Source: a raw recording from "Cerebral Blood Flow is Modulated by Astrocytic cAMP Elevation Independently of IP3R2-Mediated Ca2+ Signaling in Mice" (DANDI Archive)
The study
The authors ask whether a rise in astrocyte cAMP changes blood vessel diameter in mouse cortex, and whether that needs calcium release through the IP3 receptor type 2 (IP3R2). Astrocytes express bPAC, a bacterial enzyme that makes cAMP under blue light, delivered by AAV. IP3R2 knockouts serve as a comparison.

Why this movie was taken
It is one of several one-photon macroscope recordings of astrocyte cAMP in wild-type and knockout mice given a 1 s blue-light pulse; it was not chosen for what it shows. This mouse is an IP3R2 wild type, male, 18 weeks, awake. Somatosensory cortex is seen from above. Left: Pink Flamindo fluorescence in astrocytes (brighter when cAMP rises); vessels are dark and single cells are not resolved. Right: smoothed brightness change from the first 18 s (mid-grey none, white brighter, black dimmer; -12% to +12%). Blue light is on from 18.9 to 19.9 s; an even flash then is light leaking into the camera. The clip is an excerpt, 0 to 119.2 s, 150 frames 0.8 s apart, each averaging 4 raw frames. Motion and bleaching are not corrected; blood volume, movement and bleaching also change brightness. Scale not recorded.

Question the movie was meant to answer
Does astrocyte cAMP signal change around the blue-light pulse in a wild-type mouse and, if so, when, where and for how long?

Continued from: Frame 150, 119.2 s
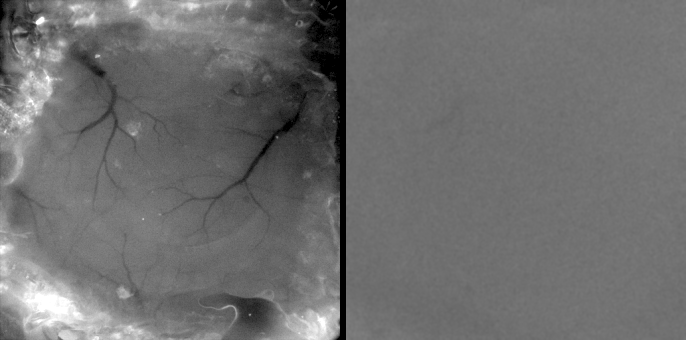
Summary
Astrocytes make cAMP with adenylyl cyclases and remove it with phosphodiesterases; here, light-activated bPAC adds a synthesis route that bypasses their receptors. Before the pulse, cortical Pink Flamindo wavered by about half a percent, apart from a brief disturbance, mainly along the vessels, near 15 s that had reversed before the light. During the flash (19.2 s) leaked light hid any response. In the dark afterward, the central signal stood 5 to 6% above baseline at 20.8 s, climbed to 7 to 8% by about 24 s and stayed there to about 40 s, as if bPAC synthesis outlasted the light and then came into balance with breakdown; in oocytes bPAC activity decays in the dark with a time constant near 10 s [PMC8522238]. It eased to 6% at 43.2 s, half the plateau at about 56 s and 2% at 63.2 s, and on average met baseline near 80 s. Astrocytes across the cortex rose together, with no travelling front; the outer cortex recovered a few seconds ahead of the centre, and the brightest central patch faded last, after about 100 s. The vessels showed only brief fluctuations and no lasting calibre change. A slow downward drift, probably bleaching, continued to 119.2 s.

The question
Yes for the signal, with limits on its cause. Astrocyte Pink Flamindo is raised in the first fully dark frame (20.8 s), climbs until about 24 s, plateaus to about 40 s, and declines through 43.2, 52.8 and 63.2 s, lasting roughly 60 s on average and longer in central patches. The rise is broad, strongest over central cortex and weaker toward the rim. The climb in darkness rules out leaked light and makes cAMP the best explanation; direct sensor photoactivation fades within a second or so in a related sensor [PMC3586699]. A second recording of this mouse repeats the shape, at 6 to 7%. Onset is hidden by the flash, the endpoint is blurred by drift, and without a bPAC-free control a sensor or blood-volume contribution cannot be excluded. This movie alone cannot say what IP3R2 contributes, but two knockout recordings show rises within the range of the wild types, so the cAMP signal itself does not appear to need IP3R2.

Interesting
1. The signal climbs for a few seconds after the light ends, then stays flat for about 16 s. bPAC may close slowly, the sensor may lag by up to about 5 s [PMC5544736], or saturation may flatten the peak. I am confident of the shape, less of its cause: two other wild types and two knockouts show little or no such climb. Varying pulse length, adding a phosphodiesterase inhibitor and omitting bPAC would separate these.

2. Faint brighter areas in central cortex outlast the average response. The strongest keeps its full local contrast until about 54 s, two thirds of it at 74 s and a third at 95 s, and loses it by about 115 s. The same places return in the second recording of this mouse. Some astrocyte groups probably make more cAMP, clear it more slowly or carry more sensor; bleaching is unlikely because the areas copy the response and then fade. Confidence is moderate. Expression maps and two-photon imaging would test it.

3. Both large vessel trees pale together near 15, 86, 90, 101 and 105 s, and one more clearly than the other near 28 s, with the window corner brightening around the same times. Arousal or movement may briefly reduce blood content or shift focus. I am confident the episodes recur and that the first precedes the pulse, but not of their cause. Motion correction, pupil and movement tracking, and a fluorescent plasma dye could resolve it.

